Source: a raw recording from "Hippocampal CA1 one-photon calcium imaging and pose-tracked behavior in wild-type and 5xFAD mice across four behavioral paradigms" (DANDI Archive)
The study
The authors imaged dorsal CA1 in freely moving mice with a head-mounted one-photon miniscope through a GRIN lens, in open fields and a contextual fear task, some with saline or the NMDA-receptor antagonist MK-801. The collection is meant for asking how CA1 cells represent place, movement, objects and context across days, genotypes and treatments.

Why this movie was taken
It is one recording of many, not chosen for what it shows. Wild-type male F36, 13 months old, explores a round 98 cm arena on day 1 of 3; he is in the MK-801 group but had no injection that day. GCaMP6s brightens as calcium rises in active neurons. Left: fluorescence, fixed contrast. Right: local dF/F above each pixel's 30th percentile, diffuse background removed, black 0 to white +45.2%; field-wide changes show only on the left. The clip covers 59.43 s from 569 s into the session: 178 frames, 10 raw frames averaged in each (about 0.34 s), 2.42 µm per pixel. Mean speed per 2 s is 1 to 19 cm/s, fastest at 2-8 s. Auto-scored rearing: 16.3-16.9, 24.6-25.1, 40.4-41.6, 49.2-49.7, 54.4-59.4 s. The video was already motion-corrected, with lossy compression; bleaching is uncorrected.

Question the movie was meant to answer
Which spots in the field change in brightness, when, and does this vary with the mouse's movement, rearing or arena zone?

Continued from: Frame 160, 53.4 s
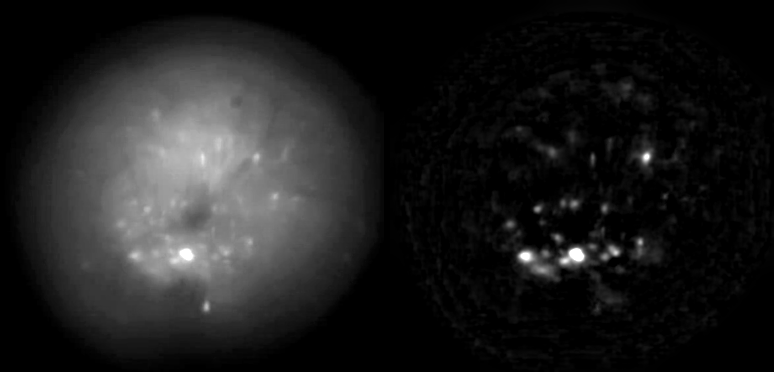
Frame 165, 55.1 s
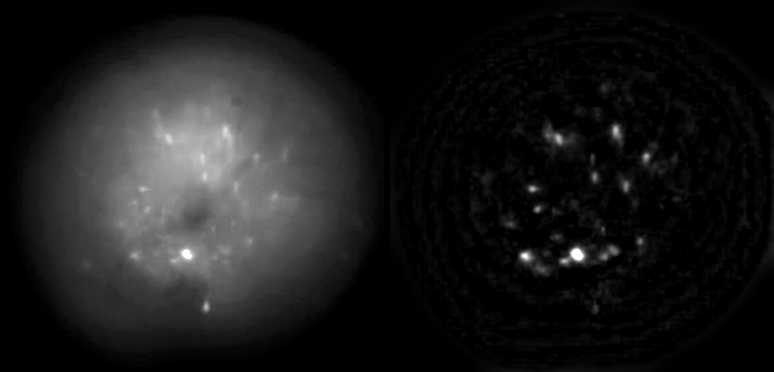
CA1 adds a second set of cells above the dark patch as the last rear begins (scored from 54.4 s), while the lower cells recruited earlier stay active. At 54.1 s an upper-left pair, an upper streak, a cell on the left and another right of the patch all emerge from near baseline. They strengthen over the next 0.3 to 1 s, and a cell just above the patch follows, bright by 54.7 s. These onsets cluster within about 0.7 s, so shared input is possible, but the first just precede the scored rear; approach or slowing could have started them and rising continued them.

The bright lower cell remains saturated, suggesting continued firing, whereas the upper-right cell, the pair at the patch's upper edge and the diffuse lower-left source fade gradually, consistent with calcium clearance.

Upper cells join here at the rear's start, which weakens the earlier suggestion that they are typically recruited 2 to 3 s after one.

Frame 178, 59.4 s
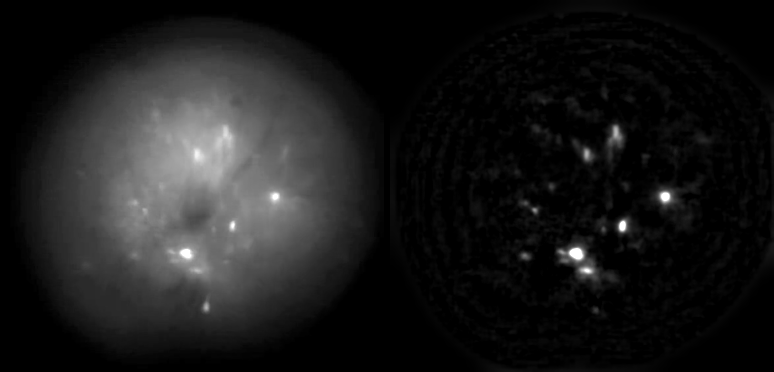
CA1 activity runs down through most of this 5 s rear, then a few cells fire strongly at its scored end. The upper-left pair, the cells right of the dark patch and the lower-left cell fade over 2 to 4 s as calcium clears, so being upright does not by itself hold this set active. The mouse moves at only about 1 cm/s, and activity also ran down when it stood nearly still without rearing at 44 to 48 s, so low speed alone could account for the decline. Two neighbours on the left are the exception: one strengthens by 56.4 s, the other by 57.1 s, and both then weaken. The upper streak stays lit, and the lower bright cell dims until about 58 s, then brightens again, suggesting renewed firing.

Between 58.8 and 59.4 s, a right-hand cell and another below and right of the patch jump from near baseline to very bright, with a cell just above the patch. A source beneath the lower bright cell also surges from faint haze. Such near-coincident bursts could reflect shared input. Preparation to descend or a changed view are possible triggers, but scoring and clip end together, so the descent cannot be tested.

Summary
Dorsal CA1 neurons integrate CA3, entorhinal and local inhibitory input. Firing admits calcium, and GCaMP6s reports it with fast onsets and slower decays (time constant about 2 s for isolated events here). A sparse active set was continually replaced. Cells took turns during the fastest running (2-8 s) and kept doing so as the mouse slowed. Activity was sparse near 15 s, then broadened through staggered onsets around the first rear to 19.5 s. A second wave began before the rear at 24.6 s, and successive groups followed to 29.9 s. After a lull near 32 s, different cells restarted without rearing. A narrow set during the third rear gave way to a modest new one at its end; activity then fell to its lowest level while the mouse stood nearly still (42-48 s), and restarted just before the fourth. New groups joined at 52.7-54.7 s, straddling the start of the final rear, then mostly faded; a few cells fired strongly at 58.8-59.4 s. About two in five bright sources lit more than once, so turnover meant reuse as well as replacement.

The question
The movie answers this partly. Which spots changed, and when, is clear: at 18.1, 29.9, 43.6 and 59.4 s, the 10 to 21 lit sources share only two or three between successive times. How many cells are active follows speed loosely: about 10 sources at 2 cm/s or less, 15 at 3-6 and 17 at 7 or more (rank correlation 0.68 over 2 s bins), with the field-wide glow moving the same way. This comes mostly from the second half, and two of four other mice showed at most a weak version of it, so it is tentative. In other work, CA1 transients were also more frequent in active than inactive periods (PMC4221229). Rearing adds nothing clear: the long rear had as many active sources (10) as standing nearly still (9), onsets preceded the rears at 24.6, 49.2 and 54.4 s, a restart near 32.9 s had no rear, and leading cells differed. That does not make CA1 idle in rears; in rats, silencing it then impairs spatial memory (PMC10105745). For arena zone, the mouse was scored in the centre at 2.2-6.4, 21.4-22.1 and 31.5-32.3 s, otherwise in the middle. Active counts were alike in the centre (16) and in the middle at 5 cm/s or more (16). With three brief visits, none to the wall and no exact path, place fields cannot be tested.

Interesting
1. One lower cell switched on near 3.8 s, stayed bright through running and two rears, then dimmed slowly from the late 20s and was dark by about 43 s. Its decay took 6 to 9 s per e-fold, far slower than most events here, so waning firing or unusually slow calcium clearance are both possible. It could have a broad place field, a context-related signal, be an interneuron (the CAG promoter does not exclude these) or be an unhealthy cell. The time course is well supported above a saturated display; the cause is unknown. Unclipped traces over whole sessions and cell-type labelling would test this.

2. The bright cell below the dark patch and the source beneath it brighten together near 29.9 and 59.1 s, but the upper one starts alone at 21.2, 41.0 and 52.7 s. Scattered light alone is therefore unlikely. Over the whole clip their traces are no more alike (correlation 0.28) than when shifted in time, so the shared events may be chance; overlapping place fields or shared input stay unproven. Source-separated traces over longer recordings would test coupling.

3. A spot at the bottom edge of the active region is bright in raw fluorescence throughout, varying by only about 5% (standard deviation), with little dF/F signal. It may be an unhealthy, calcium-loaded or overexpressing cell, or autofluorescent material in this older mouse. Its steadiness is fairly certain; its identity is a guess. Calcium-independent excitation and histology could distinguish these.

